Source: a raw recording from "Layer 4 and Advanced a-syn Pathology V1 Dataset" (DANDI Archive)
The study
Alpha-synuclein preformed fibrils, which seed Lewy-like aggregates, were injected into mouse primary visual cortex (V1), and neuronal calcium was imaged there in living mice: layer 4 at 3-6 months after injection, and another mouse line at a more advanced stage.

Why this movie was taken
It is one of many runs in the collection, not chosen for what it shows. It is a spontaneous activity run (not a visual stimulation run) from Scnn1a-Cre:GCaMP8s mouse 1158, 3 months after injection; the file does not say whether this mouse got fibrils or was a control. Two-photon imaging of GCaMP8s, a calcium indicator mainly in layer 4 excitatory neurons, brighter when they fire; it does not label aggregates. Left: fluorescence, fixed contrast. Right: dF/F of the same field against each pixel's 30th percentile in this clip, black 0% to white +133%; fine speckle is noise, embossed edges are tissue motion. Excerpt of raw frames 1260-1859 of 3000 (10 Hz), 4 averaged per frame, 150 frames, 0-59.6 s on the clip's clock; rigidly aligned and smoothed; bleaching not corrected. Depth and scale not recorded; view may be rotated or mirrored.

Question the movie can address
Which cells change in brightness without a visual stimulation protocol, when, and how are these changes distributed in time and across the field?

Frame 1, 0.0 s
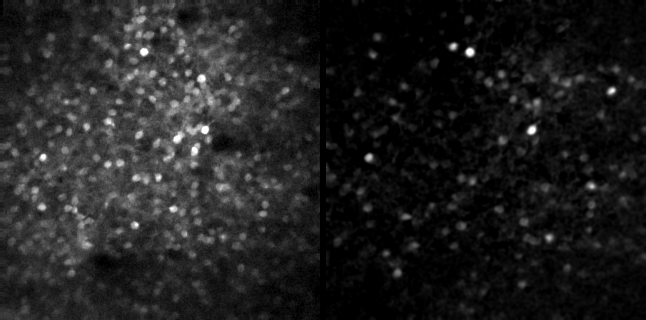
Layer 4 of primary visual cortex is the main input stage for visual signals from the thalamus, and its excitatory neurons also excite one another and drive neurons in other layers, held in check by local inhibitory cells. Here many of those excitatory neurons carry GCaMP8s: spikes open voltage-gated calcium channels, calcium enters the soma and binds the indicator, and fluorescence rises quickly, then decays over a fraction of a second or longer after firing stops. The packed small somata in the fluorescence view fit a layer 4 population, and the dark gaps among them are probably blood vessels. With no visual stimulation protocol, the run probes activity that the circuit, its thalamic input and the animal's behavioural state generate. Aggregates are unlabelled and this mouse's treatment is unknown, so pathology cannot be read from it.

At the start the network is sparsely active. A handful of scattered somata, including two close neighbours, stand well above their own baseline in dF/F, while dozens show weak elevations and most stay near rest. Some somata that are bright in raw fluorescence barely register in dF/F, so their brightness probably reflects high indicator content or resting calcium rather than a current burst of spikes.

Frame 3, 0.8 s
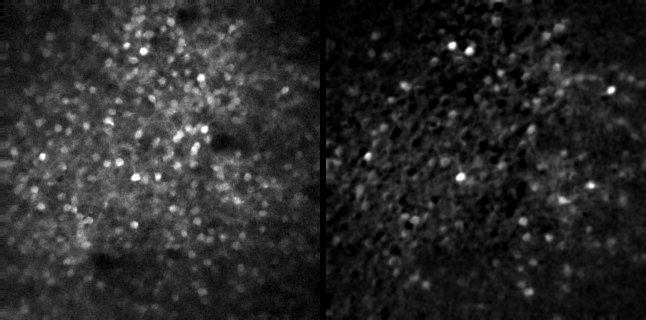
Activity passes from some neurons to others rather than rising everywhere at once. Near the centre, one soma goes from almost baseline to a moderate rise at 0.4 s and saturates the dF/F scale by 0.8 s. This steep, stepwise climb suggests a burst of spikes adding calcium faster than the cell clears it. A thin process leading from that soma is faintly lit too, probably a proximal dendrite. Meanwhile the strongly active cell beside the dark, probable vessel gap fades over the same 0.8 s, as expected if its firing stopped and calcium was being pumped out and unbound from the indicator. The two close neighbours stay high, the weaker one gaining.

A diffuse haze between somata also strengthens, by about 12% within 0.8 s and across the whole field. A small tissue displacement embosses cell edges at 0.8 s, but sideways movement alone would not raise the tissue between cells everywhere, and resting somata keep their contrast, which argues against a focus shift. Calcium in the labelled dendrites and axons of many mildly driven cells is therefore the likelier source, although dim somatic changes here remain unreliable.

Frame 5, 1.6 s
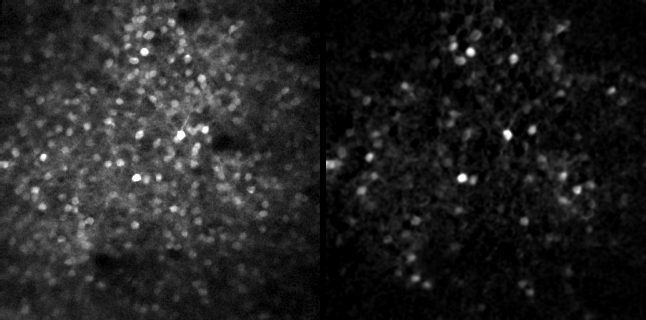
Firing keeps moving among individual layer 4 neurons while the widespread signal subsides. Beside the dark, probable vessel gap, one soma goes from near baseline at 1.2 s to saturating dF/F at 1.6 s. Thin processes attached to it light up too, probably proximal dendrites where back-propagating spikes open calcium channels. The central soma stays saturated, so it has probably kept spiking, and its immediate neighbour rises more modestly. Of the original close pair, one fades while the other holds. Toward the field's edge, one cell fades as a nearby cell rises. Neighbours therefore do not switch together, suggesting that each cell's own mix of inputs and inhibition matters, although four-frame averaging would hide fast spike ordering.

The diffuse signal loses more than half of its rise by 1.6 s while discrete somata persist and resting somata keep their contrast against the tissue around them. That pattern fits a brief swell of neuropil calcium better than a change of focus. The dark pits weaken with it, as they would if many were silent somata outlined by brighter neuropil, with some edge distortion from movement.

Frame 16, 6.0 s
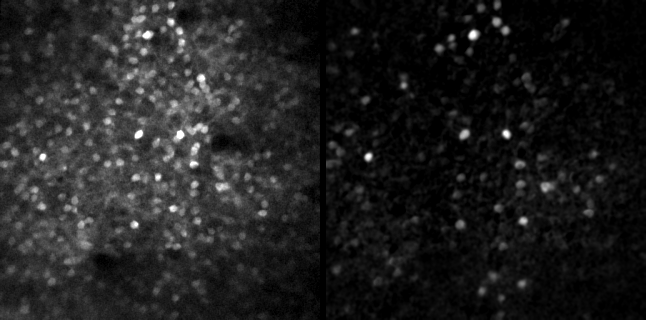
Several layer 4 neurons now hold high calcium for seconds, while others fade or join on their own schedules. The vessel-side soma dips around 3.2 s, brightens again by 4.4 s and stays high at 6.0 s. Two others join it: a cell in the upper cluster is saturated by 2.4 s, and one near the centre rises between 2.4 and 3.2 s, and both remain elevated. GCaMP8s normally decays in well under a few seconds after isolated spikes, so these plateaus probably reflect repeated firing, whether driven by thalamic input, recurrent excitation or behavioural state.

The previously saturated central soma instead falls gradually from about 2.4 s to a weak signal by 5.2 s, more like dwindling spiking than an abrupt stop. Between 5.2 and 6.0 s, a few somata near the vessel gap brighten together, a hint of shared input, but once only. Embossed edges near 4.0 s make weak changes then unreliable, unlike the persistent somatic signals.

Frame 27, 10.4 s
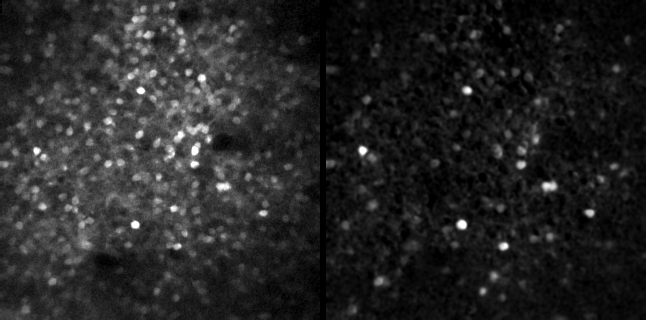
The active set turns over within a few seconds, so layer 4 keeps a sparse level of firing while changing which neurons carry it. The long plateaus end separately: the upper-cluster soma dims from 6.8 s, while the vessel-side soma and the neuron near the centre stay high until then and decline over about two seconds, suggesting that firing tapers off. Meanwhile another neuron climbs from weak at 6.8 s to saturating dF/F at 8.0 s and remains high. By 10.4 s a different soma lights up next to the edge-side cell that had faded.

Some cells do share timing. Two touching somata beyond the vessel gap brighten at 6.8 s, sag together, then brighten again by 9.6 s. A more distant soma rises with them but stays high right through their sag. A common onset with separate later courses fits input that is only partly shared, thalamic or recurrent. Neighbouring fluorescence may also mix within the touching pair, and haze at 6.8 s may inflate the first rise.

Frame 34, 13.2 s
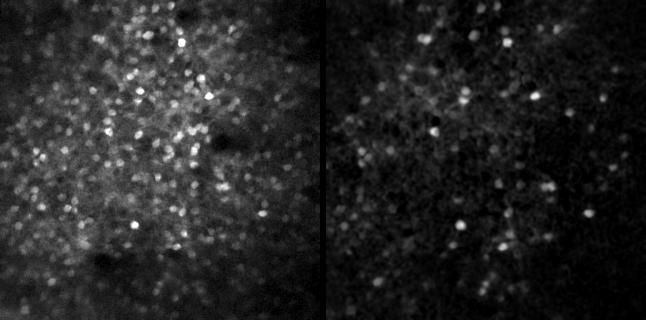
Firing keeps changing hands, including between close neighbours. Above the centre, a saturated soma dims by 10.8 s just as the cell touching it brightens, and both then hold moderate calcium to 13.2 s. On the near side of the vessel gap, another soma rises within 0.8 s to saturation at 11.2 s, then declines only slowly, which suggests a burst followed by continued weaker spiking. In contrast, a cell in the upper cluster climbs stepwise from about 12.0 to 13.2 s, as if spikes were accumulating. The edge-side soma fades, while the persistently active lower soma stays high.

The touching pair beyond the vessel gap dims by 13.2 s as a more distant soma brightens, so any input they share does not keep them locked together.

At 13.2 s, one soma lights abruptly amid haze and faint strands. The haze is regional: the tissue around this cell brightens by about 10% within 0.4 s while the region beyond the vessel gap does not brighten. Little movement accompanies it, so active dendrites and axons are its likelier source.

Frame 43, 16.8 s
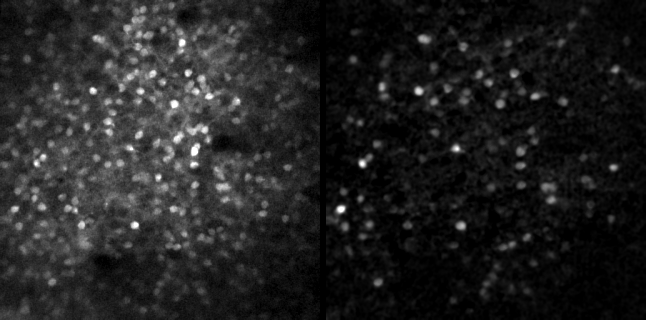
Layer 4 recruits a dispersed set of neurons almost together, while other cells keep independent timing. Between 13.6 and 14.4 s, several somata on the near side of the vessel gap brighten along with the touching pair beyond it, a distant cell near the field's edge and two cells in the upper half. This joint onset supports shared drive, perhaps thalamic or a change in behavioural state, but the responses differ: some cells saturate while the vessel-side group stays moderate and outlasts the pair's decline.

In the upper half, one soma saturates by 14.4 s and a nearby one by 15.2 s, when the first cell's touching neighbour also joins; all three weaken by 16.8 s. A small soma below climbs slowly from 13.6 to 16.0 s and stays bright, probably through continued spiking. Meanwhile, the cell that lit at 13.2 s fades, as does the upper-cluster soma.

The haze stays strongest in the upper half to about 14.8 s, while these cells are recruited, and largely subsides by 16.8 s. Its regional spread and slow decline fit calcium in dendrites and axons near the active cells, although embossing at 16.0 s still blurs dim changes.

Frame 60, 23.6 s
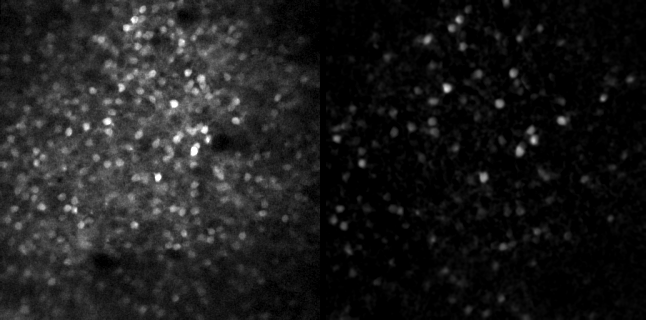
Layer 4 passes through a lull, then recruits a partly new set of neurons. From 16.8 to 19.2 s most active somata fade and none saturates by the end; the persistent lower soma loses its signal over about three seconds, and the small soma that had climbed slowly declines even more gradually, consistent with dwindling spiking. One edge-side neuron is an exception: it stays moderately bright through the lull, saturates from 20.4 to 21.6 s and subsides by 23.6 s, probably through sustained spiking of its own. At 20.0 s two distant cells are saturated: the lower one fades within about two seconds, whereas the one beyond the vessel gap stays elevated to 23.6 s, so joint onset again does not mean equal firing.

By 22.4 s three adjacent somata on the near side of the gap, almost quiet at 21.2 s, light up together and stay high. This regional co-activation resembles the earlier ones, making shared thalamic or recurrent drive more plausible, yet the touching pair beyond the gap does not join. Haze at 22.4 s may inflate that onset, but it clears by 23.6 s while the trio persists. A central soma then joins alone.

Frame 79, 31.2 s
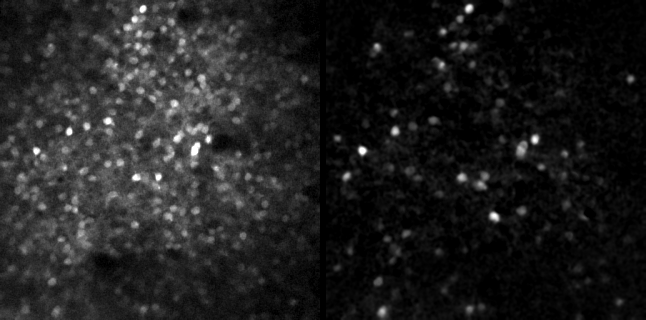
Layer 4 drops into a second lull and then re-engages with a partly different set of neurons. The trio near the vessel gap and most other active somata weaken by 27.2 s, when none saturates dF/F, and the quietest point comes at 27.6 to 28.0 s. The central soma, joined by a neighbour at 24.8 s, fades with them. The diffuse signal between cells falls by roughly a tenth as well, while resting somata keep their contrast, so reduced common drive, perhaps a behavioural-state fluctuation, explains the lull better than a focus shift. Streaked edges at 28.8 s come after it.

From 28.8 s, three somata in a row across the vessel-distant side brighten. One saturates by 29.2 s, the middle one stays weaker, and all decline by 31.2 s as a cell farther toward the edge saturates. This staggered order could reflect recurrent spread or separate inputs; one instance cannot decide. A soma below the centre climbs in steps over about 1.5 s to saturation by 30.4 s and stays bright, as if spikes were accumulating. By 31.2 s, members of the vessel-side trio and the central cell's neighbour brighten again, so recruitment partly reuses cells.

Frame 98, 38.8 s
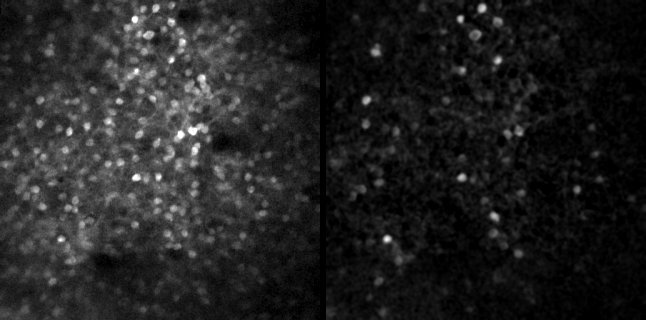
Layer 4 enters a third lull and then re-engages with many different cells, although a few neurons keep firing throughout. The saturated edge-side soma fades by 33.6 s, and the vessel-side group dwindles by 36.4 s. The soma below the centre, by contrast, stays high through the quiet period and only weakens by 38.8 s. A neuron this persistent probably keeps receiving its own excitation, or has high excitability, when common drive drops.

From 37.6 s a lower peripheral soma and one in the upper cluster are strongly bright. By 38.8 s several upper-cluster neighbours, two vessel-side somata and two lateral cells have joined. One recruit is ring-shaped, as expected when GCaMP8s is excluded from the nucleus.

The lulls, near 19, 27 and 36 s, hint at slow modulation of brain state, but three are too few to establish a rhythm. The diffuse signal also drops by about 12% near 36 s and is back by 37.2 s, before most somata rejoin. Resting somata keep their contrast through the drop, so it probably reflects quieter dendrites and axons more than a focus shift.

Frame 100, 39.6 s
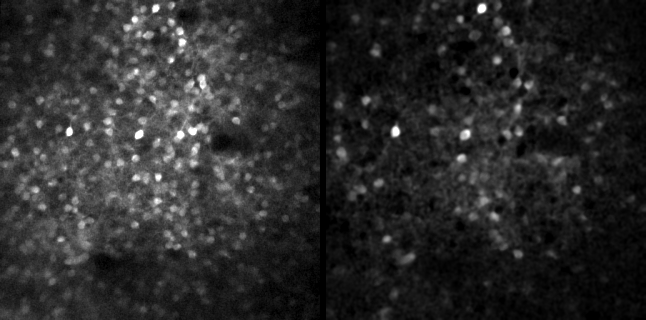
Layer 4 keeps re-engaging, but firing moves within the active set rather than building in every cell. Near the centre, one soma goes from almost baseline at 39.2 s to saturating dF/F at 39.6 s, a jump that suggests a spike burst, while a cell to its side climbs in steps, weak to moderate to saturated. The soma just below the central one rises more modestly, and one upper-cluster neuron strengthens to saturation. Over the same 0.8 s the ring-shaped recruit and the lower peripheral soma fade, and a bright soma below the centre weakens, so the shared upswing does not hold its members on together.

Haze spreads through the tissue at 39.6 s, brightening the centre by about a tenth within 0.4 s, and a thin strand lights near the upper somata, probably an active process. Cells do not shift noticeably and resting somata keep their contrast, so calcium in dendrites and axons is a better explanation than movement or a focus shift. The sharp dark pits above the vessel gap support this: they are mostly somata that stay at their own baseline while the neuropil around them brightens. Neighbours beside the pits rise at the same time, so silent and active cells sit side by side.

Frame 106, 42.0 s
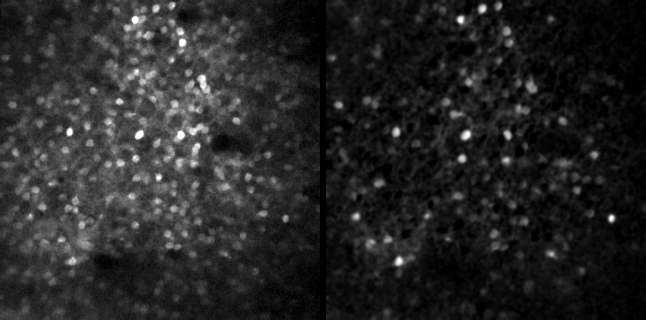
Layer 4 sustains firing in a small core of neurons while other cells switch in and out, and a new local group joins at the end. The central soma stays saturated throughout, which suggests continued spiking. Its lower neighbour peaks near 40.0 s and then eases to a lower plateau, and the bright lateral cell declines only from about 41.2 s. Beyond the vessel gap, a previously quiet peripheral soma appears at 40.4 s, saturates by 40.8 s and holds. An upper-cluster cell climbs more gradually from 41.2 s.

The central haze thins step by step to 41.2 s, losing about two thirds of its excess, and then strengthens slightly again by 42.0 s. A gradual decline like this fits neuropil calcium subsiding while the core somata keep firing. One vessel-side soma remains bright as the haze thins, so its activity is probably real.

Between 41.6 and 42.0 s several somata near the lower dark gap, also probably a vessel, brighten together, one to saturation, with a faint strand nearby. Shared input could recruit them, but mesh-like embossing sharpens at the same moment, so the weaker members need later frames.

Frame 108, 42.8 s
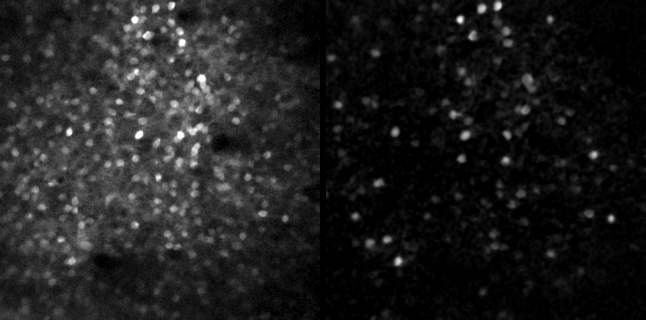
Layer 4 loses its diffuse signal within 0.8 s while many individual neurons stay active. The haze and mesh among the somata nearly vanish by 42.8 s, as the tissue between cells dims by about 8%. Resting somata hold their contrast through the fall, so quieter dendrites and axons are a likelier cause than a focus shift, although the sharp embossing that disappears with the haze was a movement effect.

Near the lower, probable vessel gap, the brightest soma and two companions remain lit as the mesh clears, which supports real local recruitment. The adjacent strand and a small soma near it fade, so their earlier signals are less secure. The central soma and its lower neighbour ease from their peaks but stay elevated, suggesting that firing is tapering rather than stopping.

Against this decline, an upper-cluster soma strengthens in steps, as do a lateral cell near that cluster and a soma beyond the vessel gap. Their rise while the background falls points to new spiking, so recruitment continues even as the core weakens.

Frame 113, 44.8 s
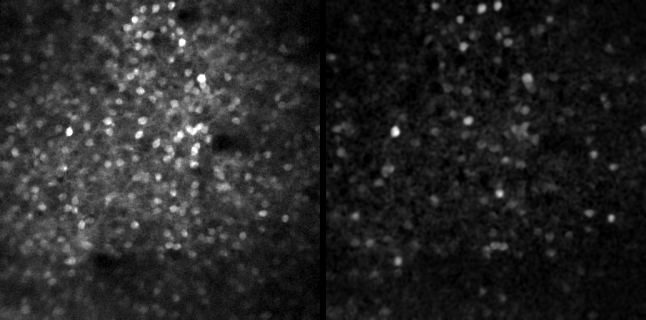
Layer 4 keeps its overall activity sparse by exchanging members, even between adjacent neurons. The central soma that carried the earlier plateau fades to weak by 44.8 s, while the soma just above it climbs from near baseline at 42.8 s to strong dF/F by 44.0 s and holds. Such opposite changes in neighbours argue against a single local drive controlling both. Below the centre, another soma, which had been bright near 40 s, jumps from weak at 43.2 s to bright again at 43.6 s and stays high, probably a second burst followed by continued spiking. The lateral soma, moderate until 44.4 s, saturates at 44.8 s.

The group near the lower, probable vessel gap dwindles, so its joint recruitment was brief. From 44.0 s, adjoining somata on the near side of the upper vessel gap brighten moderately as a blurred patch, and a row of touching somata farther down strengthens by 44.8 s. Shared input could explain both, but the diffuse signal rises by about a tenth at the same time and mixes into the somata, so these weaker rises may be inflated.

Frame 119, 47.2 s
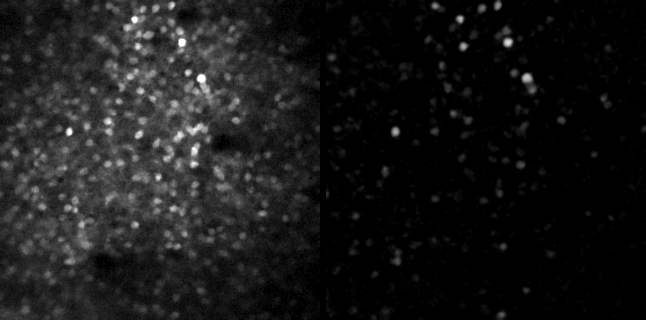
Layer 4 activity shifts toward the upper cluster and the somata between it and the vessel gap, as firing elsewhere dwindles. There, one neuron climbs stepwise from moderate at 44.8 s to saturation by 46.0 s, suggesting continued spiking. Its neighbour jumps from near baseline at 44.8 s to bright at 45.2 s, peaks at 45.6 s, then decays over about 1.5 s, more like one burst followed by calcium clearance. The cell touching its other side weakens and then returns modestly at 46.8 s. Two upper-cluster somata peak separately, at about 45.6 s and 46.4 s, so the local bias does not produce synchrony.

Meanwhile the soma below the centre, one beyond the vessel gap and the row of touching somata fade. The lateral soma declines only gradually.

At 47.2 s the diffuse signal drops by about 12% across the whole field within 0.4 s. Resting somata keep their contrast against it, so this is probably a fall in neuropil calcium rather than movement or defocus. The strongest upper somata are still bright, so their firing has not yet clearly stopped.

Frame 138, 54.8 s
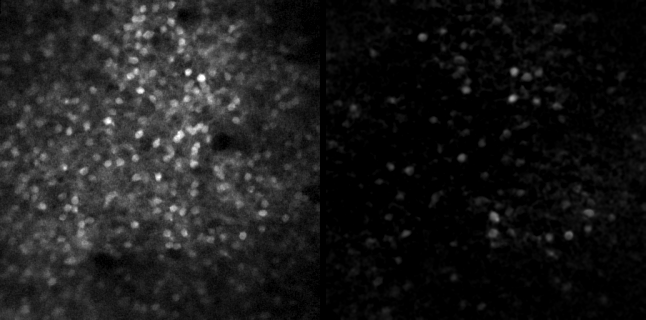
Layer 4 passes through a fourth trough and then re-engages with a partly different set of neurons. By 48.4 s even the strongest somata are weak in dF/F and the background is nearly black, the tissue between cells having lost about a fifth of its signal since 46.8 s. Resting somata keep nearly all their contrast, so this is probably a real quietening of dendrites and axons, not dimming or defocus. Two of the strongest somata fade over about 1.5 s, as calcium would clear after firing drops. Diffuse light overlies every soma, so its loss and return also makes several cells seem to dip and partly recover by 49.6 s. Troughs near 19, 27, 36 and 48 s are unevenly spaced, arguing against a fixed rhythm.

At 49.2 s a central soma, quiet since its activity near 40 s, saturates alone, stays there to 50.4 s, then declines over several seconds, probably a burst followed by dwindling spiking. Recruitment broadens by 51.2 s, although streaked cell outlines signal movement. An outlying upper soma and a neighbour of the long-active upper neuron peak around 52.4 to 53.6 s and weaken by 54.8 s. Activity then shifts to scattered lower somata at moderate levels, where one cell fades as its neighbour brightens.

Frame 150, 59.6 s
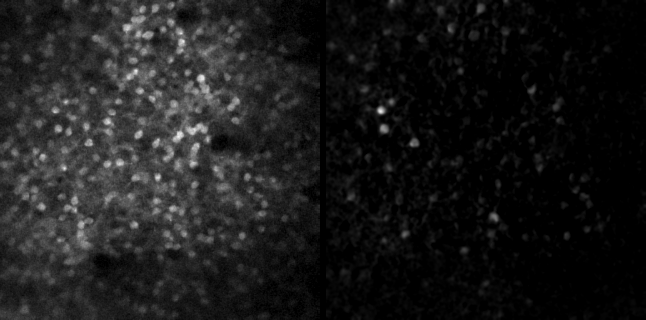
Layer 4 sinks into a fifth trough, then begins to re-engage through a small local group. The scattered lower somata and upper pair weaken within 0.8 s, and from 56.4 to 58.0 s only a few neurons stay faintly above baseline. The diffuse signal sinks too, by nearly a fifth from its level at 54.8 s, while resting somata keep their contrast, so neuropil calcium has probably fallen with somatic firing. Neither bleaching nor loss of focus explains it, since the diffuse signal is restored by 59.2 s. Troughs about 8 to 12 s apart fit irregular modulation, perhaps of behavioural state, rather than a clock.

On the vessel-distant side, one soma lights at 55.2 s as others fade, decays slowly, then rises again from 58.4 s. A neighbour brightens with it but is weak by 59.6 s, when the adjacent soma becomes the strongest in the field and another nearby joins. Local shared excitation could recruit this group, though its members still peak separately. A lower soma active before the trough also returns, so recruitment again mixes new and reused cells. Returning haze and mesh leave weaker rises uncertain.

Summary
Layer 4 excitatory neurons receive thalamic and recurrent excitation, restrained by inhibition; when they spike, calcium enters and GCaMP8s brightens. Without a visual stimulation protocol, this population stayed sparsely active while its active members kept changing. At 0.0 s a handful of scattered somata stood far above baseline. By 6.0 s several held plateaus for seconds, probably through repeated firing, and by 10.4 s largely different cells were bright. Dispersed neurons brightened nearly together at 13.6-14.4 s, and three neighbours beside the probable vessel did so at 22.4 s, suggesting shared drive, yet members faded separately. Activity thinned near 19, 27, 36, 48 and 56-58 s, and each time a mixture of new and reused cells followed. The re-engagement from 37.6 s was broad, with many moderately to strongly active cells still lit at 42.8 s. At 59.6 s a small local group led recovery. In the four later lulls the diffuse signal between cells fell by roughly 10-20% while resting somata kept their contrast, so dendrites and axons probably quietened with the somata; dimming, bleaching or defocus would have lowered that contrast too.

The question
The movie answers this partly. It clearly shows that individual somata scattered across the field change brightness at different times, some for under two seconds and others for many: clearly active sets at 0.0, 10.4, 31.2 and 42.8 s share few cells, and those at 0.0 and 42.8 s share none. Some positions recur, such as the edge-side soma bright at 10.4 and 31.2 s. Local groups form briefly (22.4 and 59.6 s) and some neighbours switch oppositely (10.8 and 42.8-44.8 s), but over the whole minute neighbouring cells were on average no more alike, and no more opposed, than distant ones. What they share is weak and field-wide. The five troughs are unevenly spaced. Weak somatic changes are less certain because of small movements and diffuse light overlying each soma. Spike order, causes of activity and any effect of alpha-synuclein cannot be read here.

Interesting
1. Population lulls recur about 8-12 s apart, with the neuropil signal falling alongside the somata. They could reflect fluctuating arousal or thalamic drive. In V1 layer 2/3, neuropil fluctuations are coherent over at least 200 micrometres and depend on brain state (PMC5519560); however, in darkness most layer 2/3 and 4 excitatory neurons did not respond to running (PMC5030095). I am fairly sure that activity falls, but unsure of the cause. Longer runs with pupil, running and a calcium-independent reference channel could test brain state.

2. A few neurons outlast common drive: the soma below the centre stayed bright from about 30 s through the lull near 36 s. It may be unusually excitable or receive persistent input. The prolonged signal is fairly clear; its cause is a guess, and slow calcium clearance is possible. Repeated sessions and targeted patch recording would test this.

3. Touching neurons sometimes swap activity, as near the centre at 42.8-44.8 s. The swaps are real, but opposed timing is about as common between distant cells as between close ones, so chance among independently timed cells is the simplest explanation and local inhibition is not needed. Longer recordings and single-cell optogenetic stimulation could still reveal a weak interaction.

